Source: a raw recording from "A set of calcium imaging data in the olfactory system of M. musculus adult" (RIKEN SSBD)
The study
In vivo two-photon GCaMP imaging of sensory neurons, their axon terminals in olfactory bulb glomeruli, and mitral/tufted cells, comparing activity during nasal airflow and during odors at several dilutions. This is one of many recordings, not chosen for what it shows; it may be uneventful.

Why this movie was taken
It is one trial of a concentration series that also includes blank and guaiacol-mixture trials. A living, tracheotomized adult mouse received artificial sniffing, one cycle per 0.6 s (inferred). Mitral/tufted cells express GCaMP3 (brighter when calcium rises); the signal is inferred to be from dendrites in glomeruli. Odor: mixture containing acetophenone, 1:300 (from the file label; proportions unknown). Stimulus times are not recorded; onset about 55 s is inferred from other trials sampled in the series, offset unknown. Both panels show the same 509 x 24 µm strip, 0.66 µm per displayed pixel. Top: fluorescence, fixed contrast, lightly smoothed. Bottom: blurred dF/F against 48-53 s: black no change, red +30%, yellow +80%, white +150% or more, blue -25%, cyan -50%. 207 frames, 0.106 s apart, each the mean of 3 scans, cover 48.0-69.8 s of a 73 s recording. No motion or bleaching correction; detector offset not subtracted.

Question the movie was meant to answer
Does mitral/tufted calcium change around the inferred odor time, and if so where along the strip, in which direction, when, and with any sniff-cycle rhythm?

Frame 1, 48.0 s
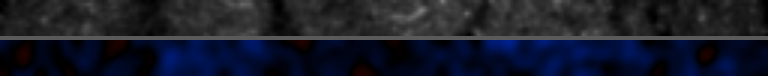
Mitral and tufted cells, the olfactory bulb's output neurons, are resting between odors here, with only the artificial sniff available to drive them. Each principal cell usually sends one apical dendrite into a single glomerulus, where it branches into a tuft and receives glutamate from the axons of sensory neurons sharing one odorant receptor. Periglomerular and short-axon cells shape that input and can suppress the tufts. The GCaMP3 signal forms several textured patches, roughly 70-120 µm wide, separated by darker gaps. That fits neighboring glomeruli packed with dendrites, although the narrow strip does not show their full outlines.

Because the mouse is tracheotomized, the imposed nasal airflow is separate from its breathing. In other work, airflow alone can activate sensory neurons mechanically, so a sniff rhythm might exist before odor. The acetophenone mixture, expected near 55 s, will test whether odor adds excitation, imposes inhibition or alters that rhythm, and in which glomeruli.

No patch is strongly active now. Calcium signal sits slightly below its 48-53 s mean in the second patch and the one right of center, and near it elsewhere. This could be a trough between sniffs, slow drift or noise; one frame cannot separate them.

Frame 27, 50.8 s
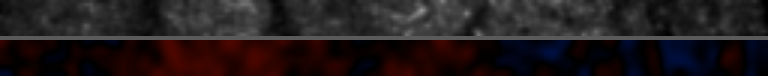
Before the inferred odor onset, the mitral/tufted tufts are already beating with the artificial sniff, and each glomerulus-like patch changes as a unit. Calcium in the second patch peaks at 48.3, 48.9, 49.5, 50.1 and 50.7 s, about 5-8% above its mean with troughs of similar depth. The right-of-center patch peaks at 48.2, 48.8, 49.3, 50.0 and 50.6 s, reaching at most about 10%. Both repeat at the 0.6 s cycle, which rules out slow drift as the main cause of the low start: that was a trough.

The right-of-center tufts lead the second by about 0.1 s, with the far-right tufts close behind them. The leftmost patch pulses more weakly and the central one barely at all, so airflow reaches glomeruli with different strength and timing. Airflow alone is known to lock receptor neurons to the sniff, partly through mechanosensation (PMC7378796), and local inhibition could set the phases. The dendritic texture stays in place, and the staggered timing argues against tissue motion.

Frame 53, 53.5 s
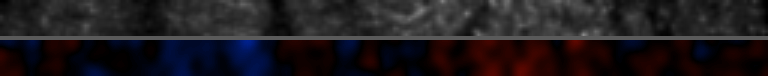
Mitral and tufted cell dendrites keep following the sniff at resting calcium levels, with no sustained excitation or suppression ahead of the inferred odor time. The right-of-center patch peaks at 51.2, 51.8, 52.4, 52.9 and 53.5 s, and the second patch follows by about 0.1 s at 51.3, 51.8, 52.5 and 53.1 s. The interval and the order both repeat cycle after cycle, so airflow-locked input with glomerulus-specific timing is now well supported rather than tentative.

At 52.1 s most of the strip is low together, by about 7-8% in those two patches. This is simply where their troughs overlap, and earlier and later troughs are as deep, so neither a focus shift nor strong inhibition is needed to account for it. The pulses are not perfectly constant: the second patch's last one barely reaches its mean, and its trough near 53.4 s is about 11% below, perhaps because baseline inhibition or receptor drive drifts slowly.

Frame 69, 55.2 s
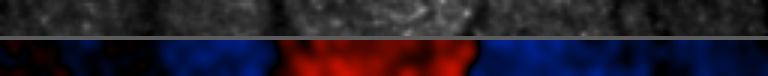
The mitral/tufted dendrites of the central patch are now activated together, the first rise there that clearly exceeds the resting fluctuations. Their calcium is within 5% of its mean through 55.1 s and about 15% up at 55.2 s across nearly the whole patch, stopping at its dark borders. That suggests tufts sharing receptor input, although this patch, roughly 125 µm wide, could hold two glomeruli. Until now it barely followed the sniff, so airflow alone drives it little. The timing fits the first odor-laden sniff, with sensory axons releasing glutamate onto the tufts, but one sample cannot yet exclude a spontaneous burst. Texture stays in place, so motion is unlikely.

The patches on either side are about 8-9% low, no deeper than their sniff troughs, so lateral inhibition is possible but not required. The second patch keeps its sniff phase, peaking near 54.9 s and falling to a trough at 55.2 s. The right-of-center patch makes only a small pulse at 54.7 s, on time, before its own trough at 55.1 s, so its rhythm continues.

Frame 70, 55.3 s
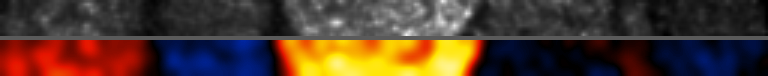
The central glomerulus is now strongly driven, and a second one is joining it. Calcium in the central tufts climbs from about 15% to roughly 75% above baseline in a single 0.1 s step, well beyond any earlier fluctuation, so a spontaneous burst is now less likely than an odor response. Receptor axons probably release glutamate onto many tufts at once, and depolarization then opens calcium channels along the dendrites. GCaMP3 is itself slow, so the underlying spiking could be even more abrupt.

The leftmost patch, near baseline a frame ago, rises about 25%, which suggests a later or weaker input, perhaps from a less sensitive receptor. The second patch, lying between these two, stays about 10% low, so excitation is glomerulus-specific rather than spreading sideways. The right-of-center patch returns to its mean as its neighbor surges, when its next sniff pulse is due, so nothing there requires lateral inhibition.

A pocket roughly 25 µm across inside the central patch rises less in relative terms. It holds a curved process already bright at rest, which lowers its percentage change; its absolute rise is also about a third smaller, so weaker input to those dendrites remains possible.

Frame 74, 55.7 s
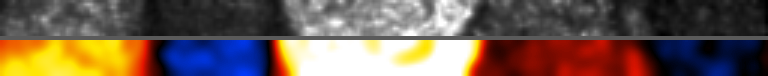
The odor response is building in steps, as expected if each sniff delivers another volley of receptor input. Calcium in the central tufts rises to roughly 110-120% by 55.4 s, holds until 55.6 s, then jumps to the display's ceiling across much of the patch. The leftmost glomerulus steps alongside it, to about 45% and then 70%. The new step begins about 0.5 s after the first surge, and since the tufts pulsed every 0.6 s before odor, these are probably the first two odor-laden sniffs. The plateau may reflect slow calcium clearance and GCaMP3 decay between volleys.

The second patch sinks to about 16% below baseline by 55.5 s, when its sniff pulse was due, and stays there. The far-right tufts also miss a pulse, lying flat near 5% below baseline since 55.2 s. Losing a regular pulse favors real suppression, probably through periglomerular or short-axon inhibition, although loss of receptor drive is possible. The right-of-center tufts are 16% up at 55.7 s and rising on schedule for their own sniff phase, perhaps the start of an odor response. With the second patch still low, a focus shift is unlikely to explain the joint step.

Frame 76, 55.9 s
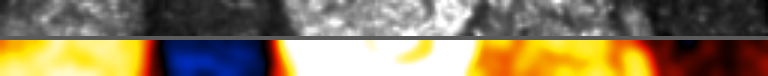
The odor has now recruited a third glomerulus. The right-of-center tufts climb from about 16% above baseline to 50% and then roughly 70% in two 0.1 s steps, so the rise I called perhaps the start of an odor response at 55.7 s was exactly that. They stayed near baseline through the central glomerulus's first surge and joined about 0.1 s after its second step. A less sensitive receptor that needed odor to build up over a second sniff could explain this, as could early inhibition that excitation has now overcome. A narrow band of tufts on their far side, cut off by a thin dark gap, rises in step with them and may be the edge of another glomerulus.

The leftmost tufts rise further, to about 95-105%, while the central ones sit at the display's ceiling, hiding any further increase; their weaker inner pocket still lags.

Between two strongly active glomeruli, the second patch remains about 10-15% low, slightly less than before. This keeps suppression plausible, although light scattered from its neighbors could mask part of it. The far-right patch has just left its flat, pulse-free low and is slightly above baseline, still within its resting range.

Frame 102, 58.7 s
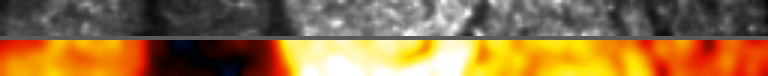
Every responding glomerulus now beats with the sniff on top of its raised calcium. The right-of-center tufts swing between about 75% at troughs and 110-119% at peaks each 0.6 s, and the leftmost between about 55-70% and 90-108%. By 58.7 s the right-of-center and central tufts are low again, but this is a sniff trough. The leftmost peaks do shrink, from about 105% near 57 s to 88% at 58.3 s, so adaptation or growing inhibition is already reducing that response.

A fourth glomerulus joins in sniff-sized steps: far-right calcium peaks at 25% at 56.2 s, 48% at 56.8 s and about 55% by 57.3-57.9 s. A less sensitive receptor or slowly waning inhibition could explain a build-up over three sniffs. These tufts now peak about 0.1 s after the second patch, whereas they led it before odor, so the response changes timing as well as size.

The second patch emerges from suppression pulse by pulse, peaking near baseline at 56.6 s, then at 10%, 15% and 19% by 58.4 s, while its neighbors stay active. Inhibition that simply tracks neighboring output is therefore too simple; it may have faded, or growing excitation may now offset it.

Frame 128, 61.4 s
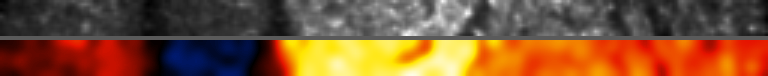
The mitral/tufted response divides in two here: the leftmost glomerulus fades steadily through successive sniffs, while its neighbors hold until about 60.9 s and then drop together. Leftmost peaks shrink from about 75% at 58.8 s to 40% at 60.7 s, which fits receptor adaptation or growing inhibition particular to that glomerulus. The central tufts still peak near 130-140%, the right-of-center near 105-115% and the far-right near 40-50%. Their falls between peaks, including the one at 60.4-60.5 s, are sniff troughs.

The second patch, suppressed at onset, keeps strengthening, its pulses growing from about 20% at 59.0 s to 30% at 60.8 s. Rising receptor drive or fading inhibition could do this.

The next sniff is much weaker. At 61.2 s the right-of-center tufts reach only about 70% and the central ones 115%, and the second patch misses its pulse, falling to about 5% below baseline by 61.4 s. So sudden a shared loss suggests the odor has ended or its drive has collapsed. The far-right tufts still rise, to about 40% at 61.4 s, which argues against a uniform focus shift.

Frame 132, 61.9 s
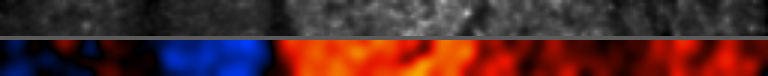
The mitral/tufted tufts are losing calcium together, and the waning has become a steep, shared decline. Over 0.5 s the central tufts fall steadily from about 95-100% to 40% above baseline, the right-of-center ones from about 50% to 15%, and the leftmost from about 17% to baseline. These three, which had pulsed at every sniff, show no new upstroke, so receptor input has probably weakened, perhaps because the odor ended. The smooth fall would then reflect calcium clearance and slow GCaMP3 decay.

The far-right tufts behave differently: they make a normal pulse, reaching 43% at 61.5 s before a trough near 20%, so the late responder outlasts its neighbors and still receives sniff-timed input.

The second patch's drop now persists and deepens to about 16% below baseline, similar to its depth at odor onset, while its neighbors weaken. Lost drive or lingering inhibition fits better than inhibition tracking neighboring output. Texture stays in place and the far-right pulse continues, so a focus shift is unlikely to cause the shared dimming.

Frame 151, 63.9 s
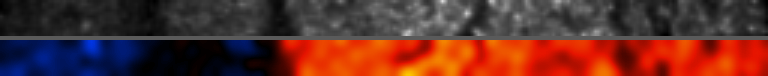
Receptor input is still reaching some mitral/tufted tufts: the central glomerulus falls further, to about 23% above baseline at 62.2 s, then rebounds to 70% by 62.6 s. It then pulses at the sniff interval, peaking at about 57% at 63.2 s and 46% at 63.8 s. Odor offset remains possible, but calcium clearance alone cannot produce that upstroke. Lingering odor could drive it, as could odor-free airflow acting on tufts released from inhibition.

The far-right tufts keep an unbroken rhythm, peaking near 40% at 62.2, 62.8, 63.4 and 64.0 s, about 0.2 s after the central peaks. A shared focus shift cannot explain both. The right-of-center tufts stay near 10% without pulses through 62.5 s, then regain about 35% by 63.9 s while resuming small pulses, trailing the central ones as they did at onset.

The leftmost tufts sink from about 3% to 9% below baseline and lose their sniff pulses, which favors after-inhibition or lost drive over bleaching. The second patch recovers in pulses timed like the central ones, its peaks rising from about -11% at 62.1 s to near baseline at 63.9 s; the dip at 63.6 s is a sniff trough.

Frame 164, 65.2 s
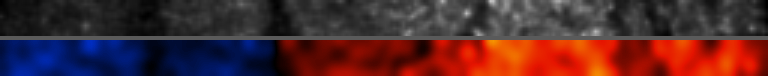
The mitral/tufted response is now shifting between glomeruli rather than fading everywhere. Central tufts, once the strongest, pulse to lower and lower peaks, about 46%, 39% and 29%, while the right-of-center tufts climb from about 35% to 44% by 65.2 s. Their regained calcium has now lasted over 1 s, so the earlier steep fall was not their final decay. Lingering odor component, slower receptor adaptation or release from inhibition could sustain them. The opposing trends make bleaching or a uniform focus shift a poor explanation.

Far-right tufts peak near 33-37% at 64.0, 64.6 and 65.2 s, with troughs near 15-17% between. That is the sniff cycle, so airflow-locked input continues there.

The second patch and the central tufts form an earlier group, peaking together near 64.4 and 65.0 s, about 0.15 s before the far-right ones, and falling together near 64.1 and 64.7 s. Those dips are evenly spaced and fit shared sniff timing. The leftmost tufts stay about 10-11% low and flat, so their undershoot persists. With their sniff pulses also gone, bleaching alone is a poor explanation.

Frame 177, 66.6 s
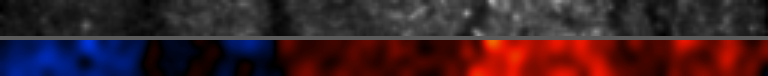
Receptor input reaches the mitral/tufted tufts as pulses locked to the sniff cycle, riding on a residual response. Far-right calcium peaks again near 31-32% at 65.8 and 66.4 s, keeping the 0.6 s spacing of its earlier peaks. The right-of-center tufts and the narrow band beside them rise with it, the former to about 44%.

The central and second glomeruli form another pair, both peaking near 65.6 and 66.2 s, about 0.15 s ahead, then falling as the right-hand pair peaks. That supports shared timing despite their opposite odor responses, and argues against focus shift alone. The offset is steady over both cycles: at 65.7 s all four are raised only because the two pulses overlap. Different input latencies or local inhibition could separate the pairs. Before odor the right-of-center tufts led the second patch by about 0.1 s, so odor exposure has reversed their order.

The second patch now swings between about 4% above and 8-10% below baseline, so its suppression has largely lifted. The leftmost tufts stay about 10-12% low without pulses, still fitting after-inhibition or lost drive.

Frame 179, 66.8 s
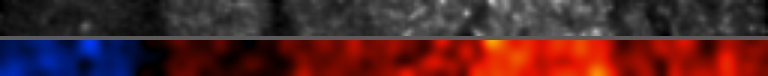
The mitral/tufted tufts are receiving another sniff-timed volley, arriving first in the second and central glomeruli. Calcium in the second patch climbs in two steps from about 2% below baseline to roughly 7% above it by 66.8 s, while the central tufts go from about 8% to 16%. This comes about 0.6 s after their shared 66.2 s peak, so it continues the pairing and the rhythm, although the rise may not have peaked yet.

The right-of-center tufts stay near 25% at 66.7 s and then reach about 35%. The far-right tufts dip slightly to 11% before returning to 20%. Their later upturn fits the lag of 0.1-0.2 s seen in previous cycles, from either slower input or local inhibition.

The central tufts nearest the right-of-center glomerulus gain slightly more, perhaps because input is uneven or two glomeruli adjoin there. The leftmost tufts remain about 11% low, so the volley is not reaching them detectably, and a uniform brightening is unlikely.

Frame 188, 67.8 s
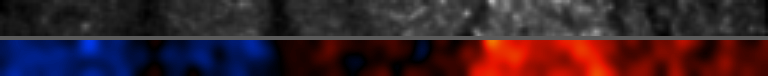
The mitral/tufted tufts follow an orderly sniff cycle while the odor response drains away from the central glomerulus. Second-patch and central tufts peak together at 66.8 s and again at 67.4 s (roughly +7% and +15%), falling between and after these peaks, the second to about 7% below baseline. The 66.8 s sample was therefore close to that volley's peak, not partway up as I allowed. Far-right tufts peak at 67.0 and 67.6 s, so their lag of about 0.15 s repeats, probably through slower receptor input or early local inhibition.

Right-of-center tufts pulse just as strongly and in step with the far-right ones, peaking near 43% at 67.0 and 67.6 s with troughs near 25-30%. This order is the reverse of the pre-odor one, in which the right-of-center tufts led the second patch by about 0.1 s. Their raised mean, near 35%, may reflect lingering receptor drive. Central calcium ends within about 5% of baseline, so sniff-timed input outlasts most of its odor response. The leftmost tufts stay about 10-11% low without pulses.

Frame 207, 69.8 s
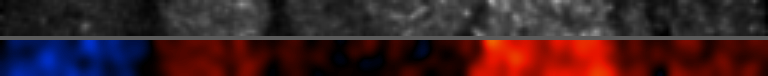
The mitral/tufted tufts have returned to a sniff-paced state, with some odor after-effects remaining. The second glomerulus is back at its resting level: its calcium peaks about 9-13% above baseline at 68.0, 68.6 and 69.2 s, is rising again at 69.8 s, and falls to about 3-5% below at 68.3, 68.9 and 69.5 s. These highs continue the earlier peaks at 0.6 s spacing, showing that its odor suppression has lifted.

The far-right tufts peak at 68.2, 68.8 and 69.4 s (22-25%), about 0.15 s later in every cycle, even where the two pulses overlap. Their pulses are about twice as large as before odor. That fits the same cycle arriving later, through slower receptor input or local inhibition, and rules out shared focus shift as the sole cause.

Right-of-center calcium pulses with the far-right tufts between about 20% and 39%, perhaps on persistent receptor drive, while central calcium pulses weakly between baseline and about +14%. The leftmost tufts stay about 10% low without the sniff pulses they had before odor. Bleaching alone would not erase the pulses, so lasting inhibition or loss of receptor drive is more likely.

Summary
Mitral and tufted cells collect glutamatergic input from receptor axons through dendritic tufts in glomeruli, while local interneurons shape or suppress that input. From 48 to about 55 s, five glomerulus-like patches pulsed with the 0.6 s sniff, the central one barely. At 55.2 s the central tufts were activated, reaching about 75% above baseline at 55.3 s and the display's ceiling by 55.7 s. The leftmost tufts joined at 55.3 s, the right-of-center tufts and a narrow band beside them at 55.7-55.9 s, and the far-right tufts in sniff-sized steps from about 56.0 s. The second patch, between two excited neighbors, instead fell about 15%, recovered through growing pulses to +30% at 60.8 s and fell again from 61.4 s. The leftmost response faded from about 57 s; the others, except the far-right, collapsed after 61 s, and the central tufts rebounded to 70% at 62.6 s. By 69.8 s the second and central patches were near rest, the right-of-center tufts pulsed around +30%, and the leftmost lay 10% low without pulses. This diversity suggests glomerulus-specific receptor drive, inhibition and recovery.

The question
Yes. Calcium changes at the inferred odor time: strong central, leftmost and right-of-center increases at 55.2-55.9 s, a second-patch decrease, and a later far-right increase. The main response is absent from the blank trial of this series and recurs in all four odor trials compared, so odor is the likely cause. The blank shows only small rises, up to about 10% on average and none in the central patch, at about 55.3-61.5 s, so the delivery itself may add a little. The shared collapse just after 61 s in all four odor trials suggests that the odor lasted about 6 s. The sniff rhythm is clear in every patch before odor, though weak in the central one, and at least 80% of the faster variation in the other four fits a 0.6 s cycle. The blank shows it too, so airflow is the likely driver. Lateral image shift is at most about 0.3 µm and patches move in opposite directions, so motion alone cannot explain this. No airflow trace gives absolute phase.

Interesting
1. The second patch is suppressed at onset, yet pulses back while its neighbors stay active and falls again as they collapse. At 1:900 it stays about 10% low throughout the odor, so stronger odor may add direct drive that overcomes inhibition. In other work, increasing excitation brings stronger suppression in subsets of glomeruli (PMC11908152), and strong lateral inhibition comes from few glomeruli (PMC6367436). Confidence: high in the decrease and recovery, low in mechanism. Test: image receptor terminals and tufts together over repeated concentrations, then block GABA receptors locally.

2. Odor reorders sniff timing. Right-of-center and far-right tufts lead the second patch by about 0.1 s before odor but trail it by about 0.15 s late in the trial; in the blank the order never changes. Changed receptor latency or early inhibition could do this; slow GCaMP3 decay may add to the shift. Confidence: high in the shift, low in cause. Test: record airflow, and image receptor terminals and tufts with a faster indicator.

3. After the collapse, the central tufts rebound, the right-of-center tufts stay raised and the leftmost lose their pulses. The central rebound is absent in the 1:900 acetophenone and 1:2700 guaiacol trials and larger in the 1:300 guaiacol trial, as expected if strong odor leaves inhibition or receptor block that is then released. The blank's leftmost patch neither dims nor stops pulsing, which argues against bleaching. Confidence: high in the contrast, low to moderate in cause, with one trial per condition. Test: repeated trials with valve timing and longer recordings.

